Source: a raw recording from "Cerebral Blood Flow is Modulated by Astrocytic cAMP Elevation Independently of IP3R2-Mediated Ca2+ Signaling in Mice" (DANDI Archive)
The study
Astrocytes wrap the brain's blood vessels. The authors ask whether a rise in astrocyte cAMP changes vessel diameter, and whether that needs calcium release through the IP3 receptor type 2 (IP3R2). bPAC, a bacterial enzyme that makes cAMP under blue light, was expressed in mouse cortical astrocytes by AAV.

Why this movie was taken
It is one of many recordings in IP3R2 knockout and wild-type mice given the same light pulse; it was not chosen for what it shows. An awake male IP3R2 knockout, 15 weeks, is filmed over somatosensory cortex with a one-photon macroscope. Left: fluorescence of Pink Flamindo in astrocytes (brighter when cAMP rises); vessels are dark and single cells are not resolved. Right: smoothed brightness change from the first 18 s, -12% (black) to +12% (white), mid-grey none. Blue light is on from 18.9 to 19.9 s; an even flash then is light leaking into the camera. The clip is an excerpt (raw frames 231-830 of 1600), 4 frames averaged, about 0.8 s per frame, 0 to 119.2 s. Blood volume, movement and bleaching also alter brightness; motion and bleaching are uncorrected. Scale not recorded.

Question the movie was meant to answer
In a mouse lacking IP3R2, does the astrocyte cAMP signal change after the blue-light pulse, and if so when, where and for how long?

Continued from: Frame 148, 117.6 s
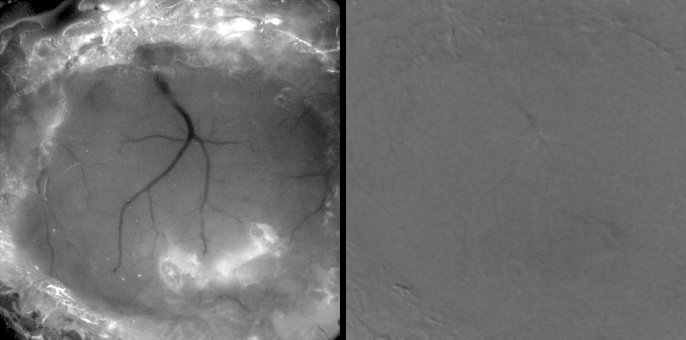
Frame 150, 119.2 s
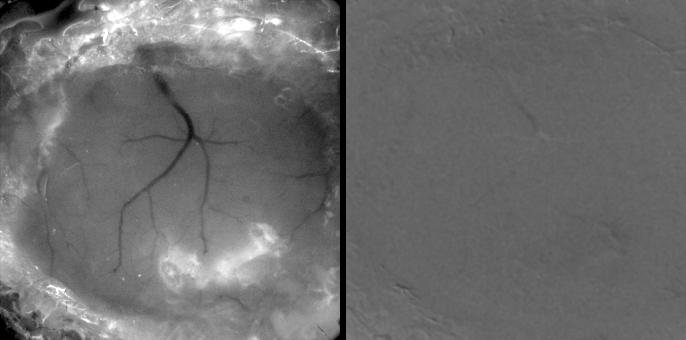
The astrocytes end the recording with no renewed cAMP rise, about 99 s after the pulse. Pink Flamindo barely changes at 118.4 s and slips by perhaps another percent at 119.2 s, to roughly 2 to 3% below baseline. The rim dims too and the tissue beside the bright patch gains no advantage, so this is within the shared fluctuations and probable bleaching seen earlier.

The main vessel stays quiet: the dark sliver above its fork persists and the fork stays faintly bright, which fits local refilling or a small brain shift. The bend is within a few percent of its starting width.

Overall, this IP3R2 knockout probably made cAMP after the pulse, most clearly beside the bright patch. The excess was largest at about 28 to 32 s, halved by 45 to 50 s, and was gone beside the patch by about 55 s and from the cortex by about 70 s. That would mean bPAC needs no IP3R2 to raise cAMP, but without a recording lacking bPAC, a sensor photoresponse or blood-volume contribution cannot be excluded. The trunk's bend dilated locally by up to about 17% from 35 to 70 s; its cause is unproven.

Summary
Astrocytes wrap cortical vessels, and bPAC lets blue light make cAMP in them directly, without receptors or, in this knockout, IP3R2 calcium release. Pink Flamindo stayed within one to two percent of baseline until the pulse, whose light masks any response at 19.2 s. As that light faded, the cortex stayed brighter than the rim from about 22.4 s, most strongly beside the bright patch. The raw peak near 26.4 s, +9 to 10% there and +5 to 6% elsewhere, was partly a fluctuation shared with the rim. The excess over the rim was largest at about 28 to 32 s, near 4% in mid-cortex and 7% beside the patch. It fell slowly from about 35 s, halved by 45 to 50 s, and was gone beside the patch by about 55 s and from the cortex by about 70 s. bPAC's slow shut-off followed by phosphodiesterase clearance probably explains this course. No second rise followed. The vessel tree swung in brightness every five to nine seconds throughout. One segment, the trunk's bend, also narrowed by about 7% until 28 s, then dilated locally from about 35 s, by up to 17% at 60 to 63 s, and recovered by about 70 s.

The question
Partly. The astrocyte signal probably rises after the pulse without IP3R2. It separates from leftover light by 22.4 s, is largest near 30 s and lasts until roughly 55 to 70 s, or 35 to 50 s after the pulse. It covers much of the cortex, strongest beside the bright patch; 36.0 s shows this best, with the upper rim near baseline. By 74.4 and 119.2 s the advantage is gone. Onset is hidden by the flash at 19.2 s. A second recording of this animal shows the same pattern, and two wild-type recordings show rises of similar size that also fade over tens of seconds, so IP3R2 is not obviously needed. These few animals cannot show whether it alters size or duration. Pink Flamindo alone barely responded to blue light in cultured cells [PMC5544736], but without a recording lacking bPAC, sensor photoresponse or blood volume cannot be excluded.

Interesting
1. The response is graded around the bright patch, whose mottled core brightens less than its border (36.0 s). Virus expression may peak there, with damaged tissue or a saturated sensor inside. The pattern is clear and recurs in this animal's other recording; its cause is uncertain. Histology for bPAC, Pink Flamindo and reactive astrocytes would test this.

2. The trunk's bend dilates alone, with both edges moving outward while the trunk above and branches below keep their width (60.8 s). It starts while astrocyte cAMP is raised and peaks when that signal has mostly gone. The same segment dilates after the pulse in this animal's other recording, but there it dilates again near 115 s with no new pulse, so a spontaneous cause is possible. The dilation is well supported; its link to cAMP is not. Repeated pulses, sham pulses and bPAC-free mice would test it.

3. The whole tree swings every five to nine seconds, and brightens most at 74.4 and 113.6 s, outlasting the tissue change at 114.4 to 116 s. Brief constriction, or emptying of a vein as the mouse moves [PMC11931294], is likelier than stray light. Movement and pupil tracking, with labelled plasma to tell artery from vein, would separate them.

